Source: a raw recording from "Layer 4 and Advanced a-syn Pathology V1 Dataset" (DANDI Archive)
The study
Alpha-synuclein preformed fibrils, which seed Lewy-like aggregates, were injected into mouse primary visual cortex (V1), and neuronal calcium was imaged there in living mice months later. The collection was made to follow activity in layer 4 and at an advanced stage of pathology.

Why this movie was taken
It is one of many recordings, not chosen for its content, and may be uneventful. It is a visual stimulation run (labelled DG, read as drifting gratings) in live Scnn1a-Cre:GCaMP8s mouse 1101, 4 months after injection; whether this mouse got fibrils or was a control is not stated. GCaMP8s, mainly in layer 4 excitatory neurons, brightens when they fire; it does not label aggregates. Left: two-photon fluorescence. Right: same field, dF/F against each pixel's 30th percentile in this clip, black 0% to white +92%; fine speckle is noise and embossed edges are tissue motion. The clip is a 59.6 s excerpt (raw frames 321-920 of 1500, 10 Hz), four raw frames averaged per movie frame (0.4 s), so fast events are blurred. Frames were rigidly aligned and smoothed; bleaching is not corrected. Stimulus times and scale are not recorded; orientation may be rotated or mirrored.

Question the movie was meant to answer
During a visual stimulation run, which cells in this field change in calcium signal, if any, when, and are changes isolated or shared?

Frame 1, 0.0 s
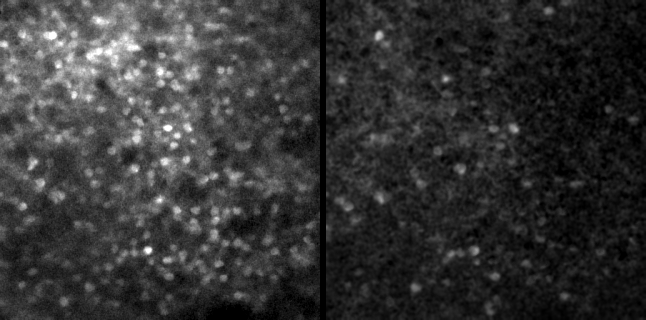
These are mostly layer 4 excitatory neurons of mouse V1, the main cortical targets of visual thalamic input. Normally, thalamic axons and neighbouring layer 4 cells release glutamate onto them; when the summed input makes a cell spike, voltage-gated channels admit calcium, which GCaMP8s binds and brightens, fading as the calcium is pumped out and buffered. In other work on mouse V1, many such cells prefer particular grating orientations or directions, so a grating should recruit a subset rather than everyone. The run probes which cells respond and whether they do so together, four months after injection. Aggregates are unlabelled and this mouse's treatment is unknown, so pathology cannot be read here.

At this moment the network is sparsely active. Scattered somata, roughly a few dozen, stand above their own low-signal baseline, a few strongly, while most of the many labelled cell bodies stay near theirs. Some cells bright in raw fluorescence barely register in dF/F, so their brightness probably reflects indicator level or resting calcium. A faint, diffuse rise between somata on one side of the field suggests weak shared activity in dendrites and axons, or out-of-focus cells. Without stimulus times, this could be grating-driven, spontaneous, or the decaying tail of earlier firing.

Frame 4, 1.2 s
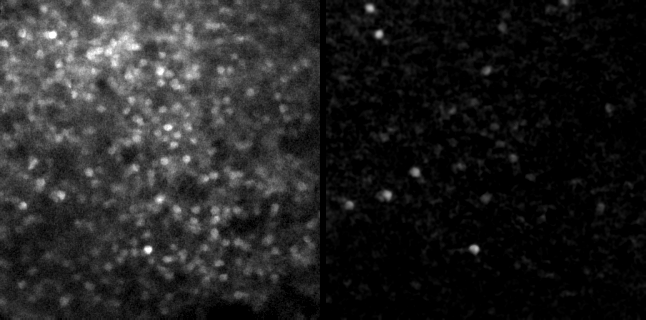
The network passes through a brief shared rise, and a small, partly different set of layer 4 cells fires strongly around it. By 0.4 s the diffuse signal between somata strengthens over much of the field, mainly on the side where it was already faint, so it was not simply a decaying tail. Around the same time a handful of scattered somata brighten sharply. Most of these are near their strongest at 0.4-0.8 s, one or two others join by 0.8 s, and several cells active at 0.0 s fade.

By 1.2 s the diffuse signal has collapsed to baseline while the strong somata remain lit, though most are dimming. Their outlasting it probably reflects larger spike bursts, whose calcium takes longer to clear, on top of weak input shared by many fine processes. A slight focus shift could contribute to the field-wide fall, but not to selective cell brightening. A grating or a spontaneous network event would both fit.

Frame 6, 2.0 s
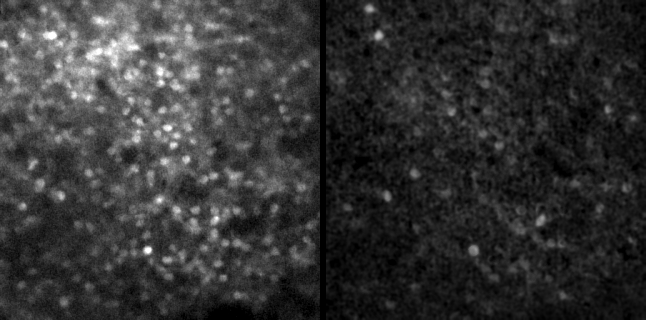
The network enters a second shared rise, about 1.6 s after the one near 0.4 s. Through 1.6 s it stays quiet, with diffuse signal at baseline. The cells that fired strongly earlier lose calcium at different rates: two neighbours at one edge and the bright isolated soma dim little, while others fade markedly. That spread could reflect different burst sizes or some continued spiking.

By 2.0 s the signal between somata has lifted across nearly the whole field, more evenly than before. One soma that was barely above baseline at 1.6 s is now clearly lit, and several others brighten weakly. Few of the earlier strong cells are re-excited, so this looks like broad, modest drive recruiting a partly different subset. A grating, spontaneous activity or an arousal change could each supply it. Slight tissue movement accompanies the rise, so some of the diffuse component may be a focus change, though not the selective soma.

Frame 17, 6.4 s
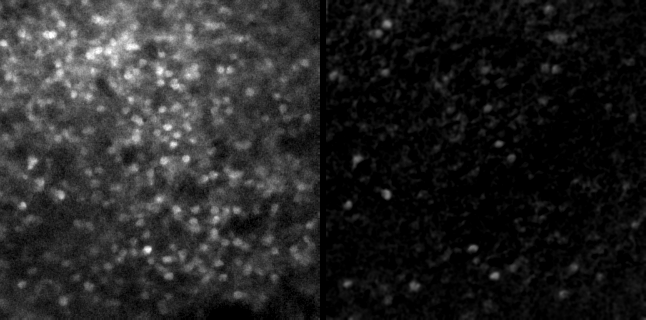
The network goes through a longer shared activation of at least 2 s, in which different cells peak at different times. The rise at 2.0 s wanes over about 1.2 s, reaching less than half by 2.8 s, yet the bright isolated soma brightens again just then, so it must have fired anew rather than simply clearing calcium slowly; it then fades.

Diffuse signal returns by 3.6 s, most in the central and lower field, spreads by 4.0 s, and is strongest on the densely labelled side at 4.4-4.8 s. Two somata near the field edges jump between 4.0 and 4.4 s: one, away from the dense patch, peaks at 4.4-4.8 s and fades, while one on the dense side stays very bright until 5.2 s. This shifting pattern probably reflects successive local populations being driven, as a drifting grating or a spontaneous wave could do. Embossed edges at 4.0 and 5.6 s show that tissue movement contributes, perhaps with a change in arousal.

By 6.4 s the diffuse signal has collapsed, leaving a few weakly lit somata whose calcium is probably still clearing.

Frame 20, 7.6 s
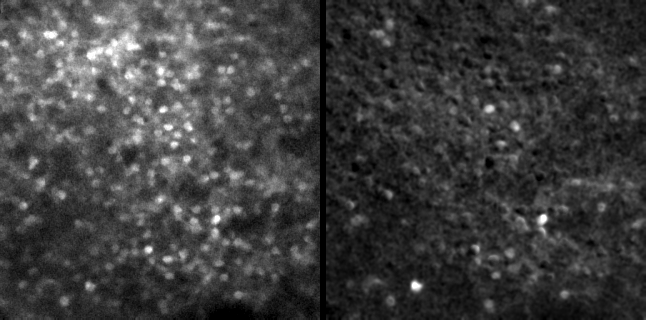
The network falls to its quietest state so far and then enters another shared rise, with a few layer 4 cells recruited far more strongly than the rest. At 6.8 s diffuse signal is near baseline and the leftover somata are still dimming, as expected if calcium from the last activation is being cleared. By 7.2 s signal lifts between somata across most of the field, and it is stronger at 7.6 s.

One soma in the lower central cluster, barely lit at 6.8 s, climbs steeply to 7.6 s. A distant soma near the lower edge surges mainly in the last step, and two central cells brighten more modestly. These cells are far apart, so they probably share input or tuning rather than local spread, either grating-driven or spontaneous.

Paired bright and dark edges at 7.6 s show tissue movement, which probably inflates the diffuse rise and could explain the crescent beside the brightest cell, but not the strong, compact somatic increases.

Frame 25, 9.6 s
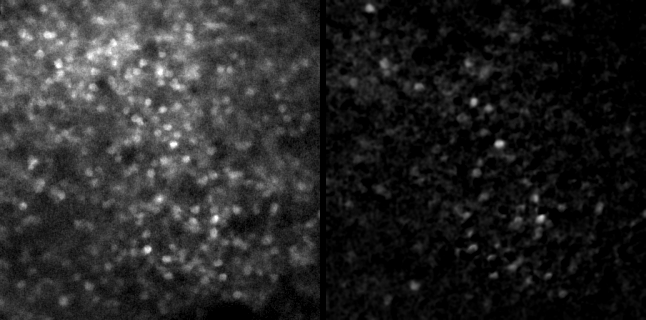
The shared activation lasts about another second while active layer 4 cells hand over, then the network falls quiet. The lower central soma stays strongly lit through 8.4 s, so it probably kept spiking, then dims. The distant soma near the lower edge fades steadily from 7.6 s, as if clearing calcium after one burst. The two central cells also fade, but a close neighbour, barely raised before, brightens by 8.4 s and peaks around 8.8-9.2 s. A second nearby soma jumps at 8.8 s, and a third, further toward the densely labelled side, at 9.2 s.

Diffuse signal shifts with them: broad until 8.4 s, biased toward the densely labelled side at 8.8 s, and near baseline by 9.6 s. Neighbours firing at different times argue against uniform drive. Differing tuning to a moving grating could explain the sequence, as could spontaneous activity. Most of the dark, cell-sized spots at 8.8-9.2 s are somata that rise less than the tissue around them without losing light of their own. Silent cell bodies amid active processes would look like this, though a slight focus shift may add to it.

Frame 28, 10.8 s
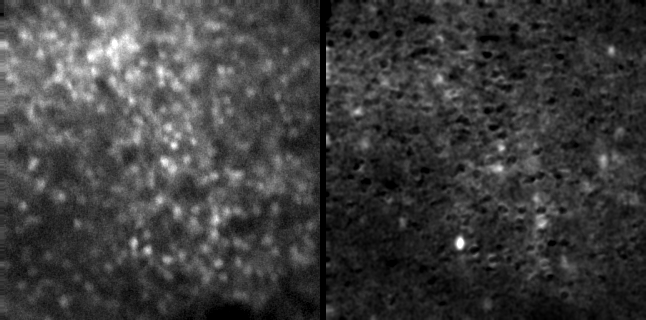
The network falls quiet, then one layer 4 cell fires far more strongly than the rest during a burst of tissue movement. At 10.0 s the field is darker between somata than at 9.6 s, and only a few cells still hold calcium. By 10.4 s a neighbouring pair in the lower central cluster stands out again, perhaps from renewed spiking. A lower-field soma, at baseline at 10.0 s, begins to rise at 10.4 s and at 10.8 s is the brightest cell, at more than twice its baseline. Its resting-bright neighbour stays visible beside it, so this is probably a new spike burst rather than a displaced cell, though a focus shift could add to it. A more modest rise appears in the central cluster.

Diffuse signal spreads from 10.4 s, but many somata turn into dark spots as the raw image blurs: by 10.8 s cell bodies have gained less than half of what their surroundings gained. Displacement and defocus probably spread somatic light into the surroundings, so this rise is weak evidence for shared firing. The animal may be moving, and in other mouse V1 work locomotion raises layer 4 activity too [PMC5030095].

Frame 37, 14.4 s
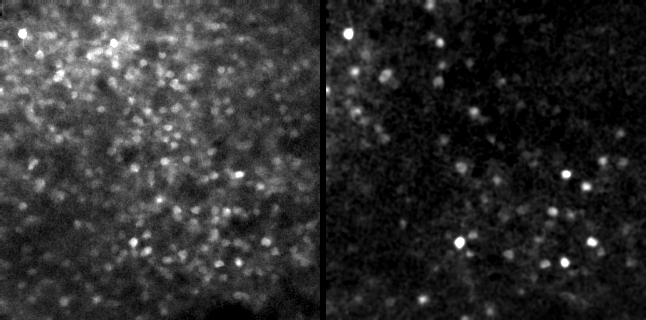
The network moves from movement-blurred activity to the clearest shared recruitment so far. Defocus is deepest at 12.4 s, when about a quarter of cell bodies fall below their own baseline, and dark spots persist to 13.2 s. Brief gains, such as two lower-central somata lit at 11.6-12.0 s, may therefore partly be focus shifts. The lower-field soma dims toward 12.4 s but is strong again from 12.8 s through 14.4 s, which favours repeated spiking over displacement. A central soma also brightens by 12.8 s.

At 13.2 s the tissue is sharper and diffuse signal lower, though not at baseline. Within the next 0.4 s, about half a dozen somata spread across the lower field, far from the densely labelled side, switch on together as signal between cells rises by more than a quarter, the largest rise so far. Cell bodies lose no light at this moment, so shared synaptic drive is likelier than movement. A soma at the far edge of the densely labelled side starts rising then and is very bright by 14.4 s, when the diffuse signal has fallen to about a third and several recruited somata remain lit, probably after larger bursts. A grating engaging similarly tuned cells would fit, as would a spontaneous event.

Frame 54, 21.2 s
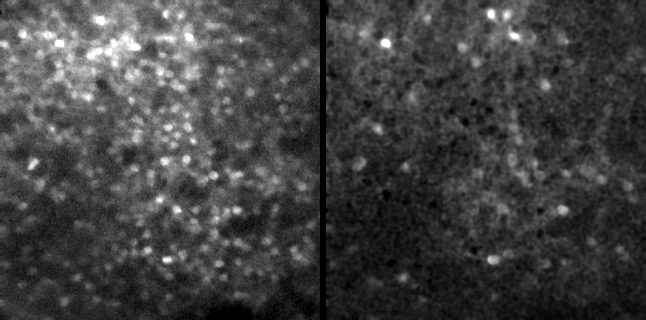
The layer 4 network turns over its active population through several shared rises and one nearly isolated burst, ending with the densely labelled side recruited instead of the lower field. By 15.6 s diffuse signal is near baseline and most of the earlier group is fading, but a few lower-field somata stay strongly lit. The brightest remains so through 16.8 s, so it probably kept spiking. By then its immediate neighbour and several distant somata brighten as diffuse signal returns, mostly on the densely labelled side.

That rise ends at 17.2 s. Another, more even one at 17.6-18.0 s brings up a different lower-field soma and is over by 18.4 s. With signal between cells still low, a soma near the far lower edge then roughly doubles its signal by 19.2 s and loses half of the gain in about 1.2 s, a burst few other cells share. Another soma rises more slowly through 20.0 s.

By 21.2 s a broad rise, building from 20.8 s, accompanies sharp brightening of four somata on the densely labelled side and more modest lower-field activity. A different grating engaging differently tuned cells could explain the switch, as could spontaneous activity. Dark, cell-sized spots at 21.2 s have not lost light, so they are probably silent somata among active processes rather than defocus.

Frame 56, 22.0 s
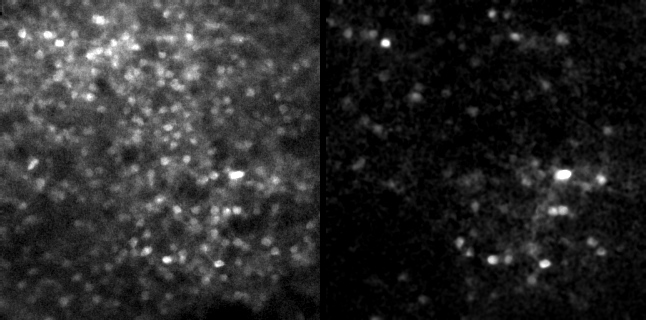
The active population shifts again within 0.8 s, from layer 4 cells on the densely labelled side to a lower-field group. By 21.6 s one lower-field soma, only modestly raised at 21.2 s, brightens steeply, and a few others begin to rise while signal between cells is still high. At 22.0 s that soma is even brighter, and roughly half a dozen others across the lower field stand out, including one beside a cell that was already lit. Three of the four cells recruited on the densely labelled side fade, but the fourth stays very bright, probably from continued spiking or a larger burst.

Signal between cells collapses between 21.6 and 22.0 s while these somata stay lit. Cell bodies held at least their resting light during the rise, so the fall more likely marks the end of broad, weak activity in fine processes than a change of focus. The staggered onset fits successive recruitment of differently tuned cells by a grating, or a spontaneous event. A faint strand below the brightest soma could be an active neurite.

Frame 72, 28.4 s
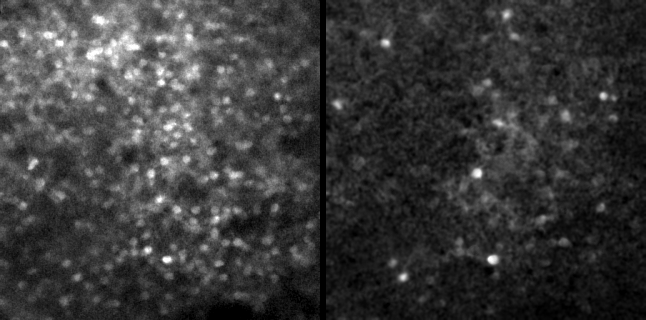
The lower-field layer 4 group stays active for about three seconds, the network falls nearly silent, and a new, scattered set then fires. The brightest site remains strong from 22.4 to 23.6 s while signal between cells is at baseline, so its spiking probably continued. Within the group one soma fades by 23.2 s as two neighbours brighten, the first peaking near 24.0 s and the second at 24.4-24.8 s, again a handover. A second shared rise accompanies them at 24.0-24.8 s; embossed edges show that movement contributes at its start. Three somata at the opposite edge fire during this rise, peaking at 24.8 s.

By 25.2 s the shared signal is gone and most of the lower-field group has dimmed, while those three are still lit. At 26.4 s nearly all calcium has cleared. The brightest "soma" now shows as two adjoining spots, so it may be two touching cells.

Weak shared signal returns at 27.2 s and is strongest centrally by 28.4 s, when about half a dozen widely separated somata stand out. Two were bright at 22.0 s and had faded, so they fired anew; a central one is newly recruited. Partial reuse fits a different grating driving overlapping tuned cells, or spontaneous activity.

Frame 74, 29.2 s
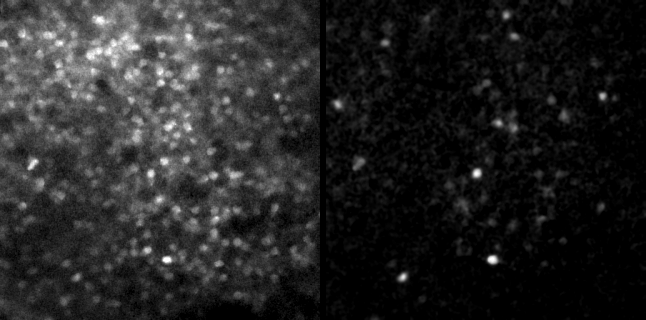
The shared activation ends within 0.8 s, while most of the scattered layer 4 set holds its calcium. Signal between cells weakens by 28.8 s and reaches baseline by 29.2 s. The brightest lower-field and central somata stay strongly lit throughout, and the soma near the lower edge brightens through 28.8 s and remains bright. These cells probably spiked more, or for longer, than the many fine processes behind the diffuse signal. By contrast, one soma on the densely labelled side fades steadily, as if clearing calcium after a single burst.

A few cells join late. By 28.8 s a close neighbour of the central active cell brightens, and so does an elongated, resting-bright cell or touching pair near the field edge; both remain raised at 29.2 s as the background falls. Such compact, staggered onsets favour local recruitment over a focus change, though neither a grating nor spontaneous drive can be singled out.

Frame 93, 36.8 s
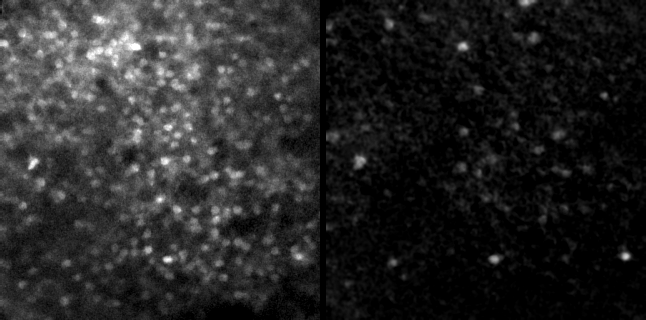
The layer 4 network is re-engaged once on its way to near silence, then a new activation narrows to the side away from the densely labelled cells. Signal between somata is at baseline at 29.6-30.0 s but returns from 30.4 s and at 30.8-31.2 s is as strong as at 28.8 s. A quiet soma on the densely labelled side fires hard at 30.8 s, and the brightest lower-field soma, dimming until 30.0 s, brightens again, so it spiked anew rather than clearing its calcium slowly. It then fades to 34.4 s. Another even rise at 32.8 s recruits few cells.

A weak, field-wide rise at 34.8-35.2 s, embossed by movement, shrinks by 35.6 s to the half away from the dense patch, suggesting local drive. There the lower-field soma fires strongly again, and a previously quiet soma near the field edge, touching the cell that fired at 19.2 s, becomes equally bright. One end of the elongated bright structure lights too, which favours two touching cells. By 36.0 s the diffuse signal has collapsed while the edge soma stays lit; a faint return at 36.4-36.8 s brings up a soma on the densely labelled side. Successive gratings or spontaneous activity could produce this shift.

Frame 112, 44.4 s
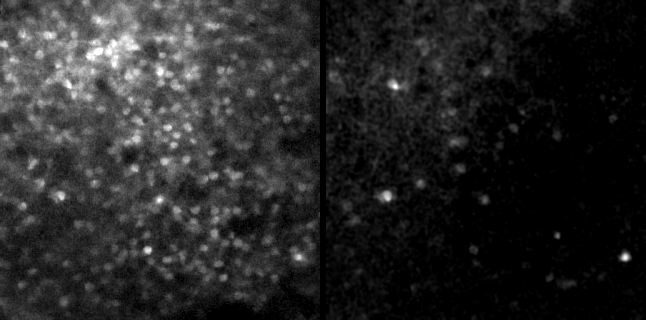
The layer 4 network stays mostly quiet for about six seconds apart from two weak shared rises, then builds a local activation centred on the densely labelled side. By 38.0 s the cells lit at 36.8 s have largely dimmed, including the elongated pair, despite a weak, even rise between somata. Near silence at 39.2 s suggests little spiking and ongoing calcium clearance. A second rise peaks at 40.4 s, partly from tissue movement, and a mid-field soma brightens with it, but few others do; both are falling by 40.8 s.

At 43.2 s the edge soma that fired near 35.6 s, faded by 42.8 s, brightens again along with two somata on the opposite side. By 44.4 s it and one of those two are brighter, the other has faded, and a previously quiet soma among the densely labelled cells fires strongly. Signal between cells rises around that soma but stays at baseline across the far half, favouring regional drive over uniform arousal or whole-field defocus. The repeatedly active lower-field soma is not re-recruited. A differently tuned or positioned stimulus response could explain this, as could spontaneous activity.

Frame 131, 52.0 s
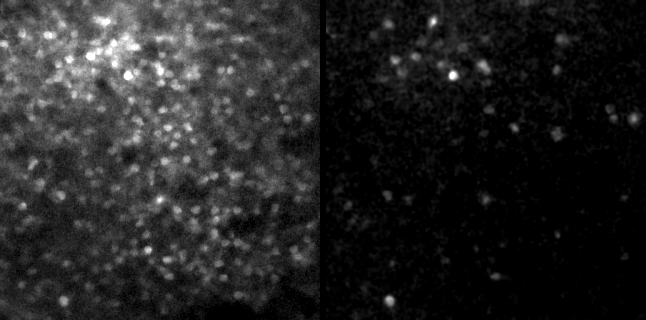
The layer 4 network lets its local activation decay, passes through two brief, weak shared rises, and after near silence recruits the densely labelled side again through mostly different cells. Signal between somata on that side is weaker by 45.6 s, while the densely labelled soma that fired at 44.4 s fades steadily, as expected after a single burst. A rise across the whole field peaks at 47.2 s, when two other somata on the densely labelled side peak and then decline; a smaller one follows at 48.4-48.8 s. The active soma on the opposite side stays bright through 47.2 s, dims by 49.6 s and rises again at 50.8 s, so it probably fired repeatedly.

An even rise at 51.2 s becomes biased to the densely labelled side at 51.6 s, when a soma there jumps from near baseline to the brightest in the field, with several neighbours and a distant lower-edge soma. By 52.0 s the diffuse signal has gone while they remain lit, probably after larger bursts. The cell that led at 44.4 s does not join, so the same patch can be engaged through different members. A differently tuned grating response or a spontaneous event would fit.

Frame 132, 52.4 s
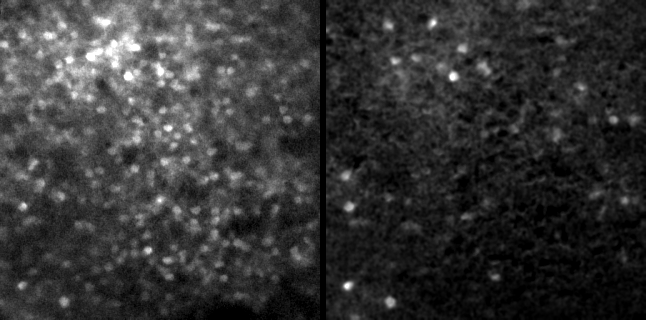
The layer 4 network enters another shared rise within 0.4 s, and a second group of cells joins those already active on the densely labelled side. Three somata along one edge of the field, well away from that patch, brighten: two were near baseline and the third only faintly lit at 52.0 s. One near the corner is now among the brightest. A resting-bright soma within the dense patch also appears, but the tissue shifts slightly at this moment, so displacement could account for it.

The leading dense-side soma stays very bright, probably still spiking or holding calcium from a large burst, while several weaker cells across the field fade. Recruitment is therefore spreading selectively rather than uniformly.

Signal between cells lifts almost everywhere, most around the dense patch, as shared activity in fine processes would produce. A slight common displacement of cells shows tissue movement, which probably adds to this rise but not to the compact somatic onsets. The fine dark spots have not lost light, so many are probably silent somata. A grating, spontaneous drive or arousal linked to movement could each contribute.

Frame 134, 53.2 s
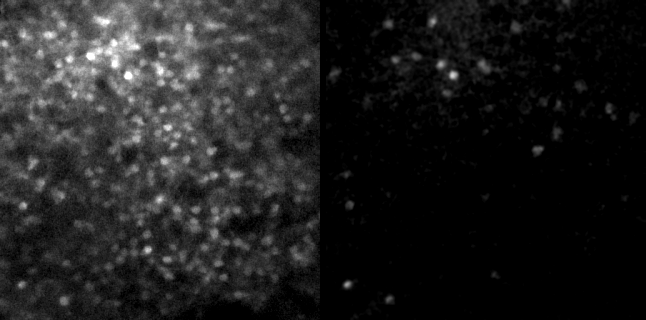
The shared rise ends within 0.8 s, while the layer 4 cells on the densely labelled side outlast it and recruit a few more members. Signal between cells weakens by 52.8 s and collapses by 53.2 s, leaving only a faint haze around the dense patch. The leading soma there dims but remains brightest. Its close neighbour, already weakly lit, brightens further at 52.8 s as the background falls, and a weaker soma beside them also appears, so local drive probably continued after the broad input waned. A mid-field soma, near baseline at 52.4 s, lights up at 52.8 s and is already dimming at 53.2 s, as after a brief burst.

The edge cells fade at different rates, consistent with calcium clearing after bursts of different sizes. The dense-patch soma that appeared during the displacement at 52.4 s is gone by 52.8 s, faster than its neighbours fade, which favours movement over a burst there. The tissue looks no sharper at 53.2 s than at 52.4 s, so the diffuse fall probably reflects waning activity in fine processes more than a return of focus.

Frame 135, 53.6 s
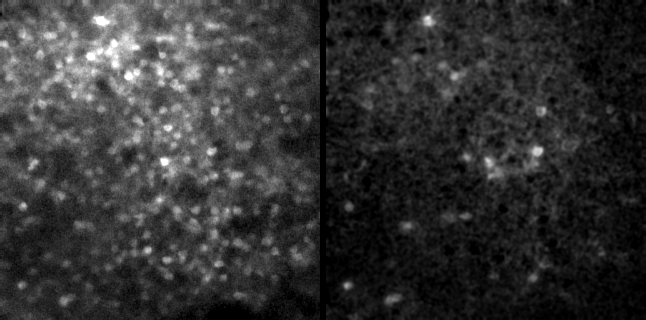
The layer 4 network starts another shared rise within 0.4 s, and its strongest activity shifts from the densely labelled side to mid-field. A central soma that was near baseline at 53.2 s brightens sharply, with a weaker one beside it. A faintly lit soma farther along becomes one of the brightest, and another switches on as a ring, as expected when GCaMP8s fills the cytoplasm but not the nucleus. Patchy signal around these cells could be active neurites or neighbouring cell bodies. A few lower-field somata brighten weakly.

On the densely labelled side, the previously leading soma and its neighbours dim. Near the field edge a soma that had been quiet becomes one of the brightest in the field, right beside the cell there that has been lit since 51.6 s and is now fading, so two adjoining neurons fire in sequence. Signal between cells rises across almost the whole field. Dark, cell-sized spots reappear, but they have not lost light, so they more likely mark silent somata than defocus. The compact mid-field increases favour selective firing, either grating-driven or spontaneous.

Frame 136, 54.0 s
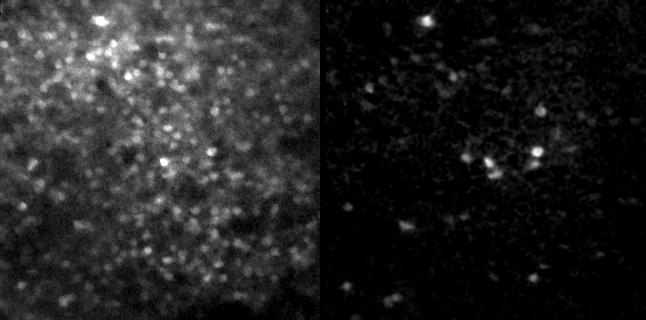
The shared rise ends within 0.4 s, but the mid-field layer 4 cells keep or raise their calcium, so the activation narrows to a small local cluster. The central soma and the brightest soma farther along both brighten while signal between cells falls to baseline almost everywhere, which probably means they kept spiking after the broad input waned. The patchy signal beside each now resolves into a compact spot, so it more likely came from neighbouring cell bodies than from neurites.

Recruitment is not confined there: the newly active soma near the field edge on the densely labelled side stays very bright, another on that side newly stands out, and one near the lower edge holds its signal as the background falls. Meanwhile, several weaker lower-field somata and the earlier dense-side leader dim, as calcium clearance would produce.

The tissue looks no sharper than 0.4 s earlier, so the diffuse fall is better explained by broad activity ending than by returning focus. Neighbours sharing tuning to a grating, or local spontaneous drive, could explain the cluster.

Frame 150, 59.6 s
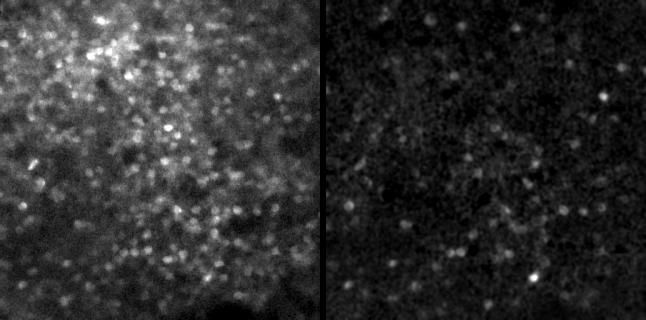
The layer 4 network hands activity from the mid-field cluster to its neighbours, falls nearly silent, then ends with a broad but weak activation. At 54.4 s a weak shared rise switches on several cells on the side away from the dense patch and a third soma beside the central pair; by 54.8 s the two leading somata dim. One of the new cells fades by 56.0 s while another brightens. During a further rise at 56.0-56.8 s the third central soma brightens again, and two distant somata, near the lower and side edges, become strongly lit.

At 57.6 s signal between cells is at baseline and most somata are dim. Embossed edges at 56.0-56.8 s suggest movement inflated the preceding diffuse rise.

By 58.8 s shared signal returns and the side-edge soma brightens again, so it probably fired anew. At 59.6 s many scattered somata are weakly lit, while a lower-field soma, raised at 54.0 s and then faded, is the brightest. Cell bodies left dark at this moment have not lost light, so they are probably silent neurons within a genuinely active field. Across the clip, brief shared rises accompany shifting subsets, compatible with grating or spontaneous drive.

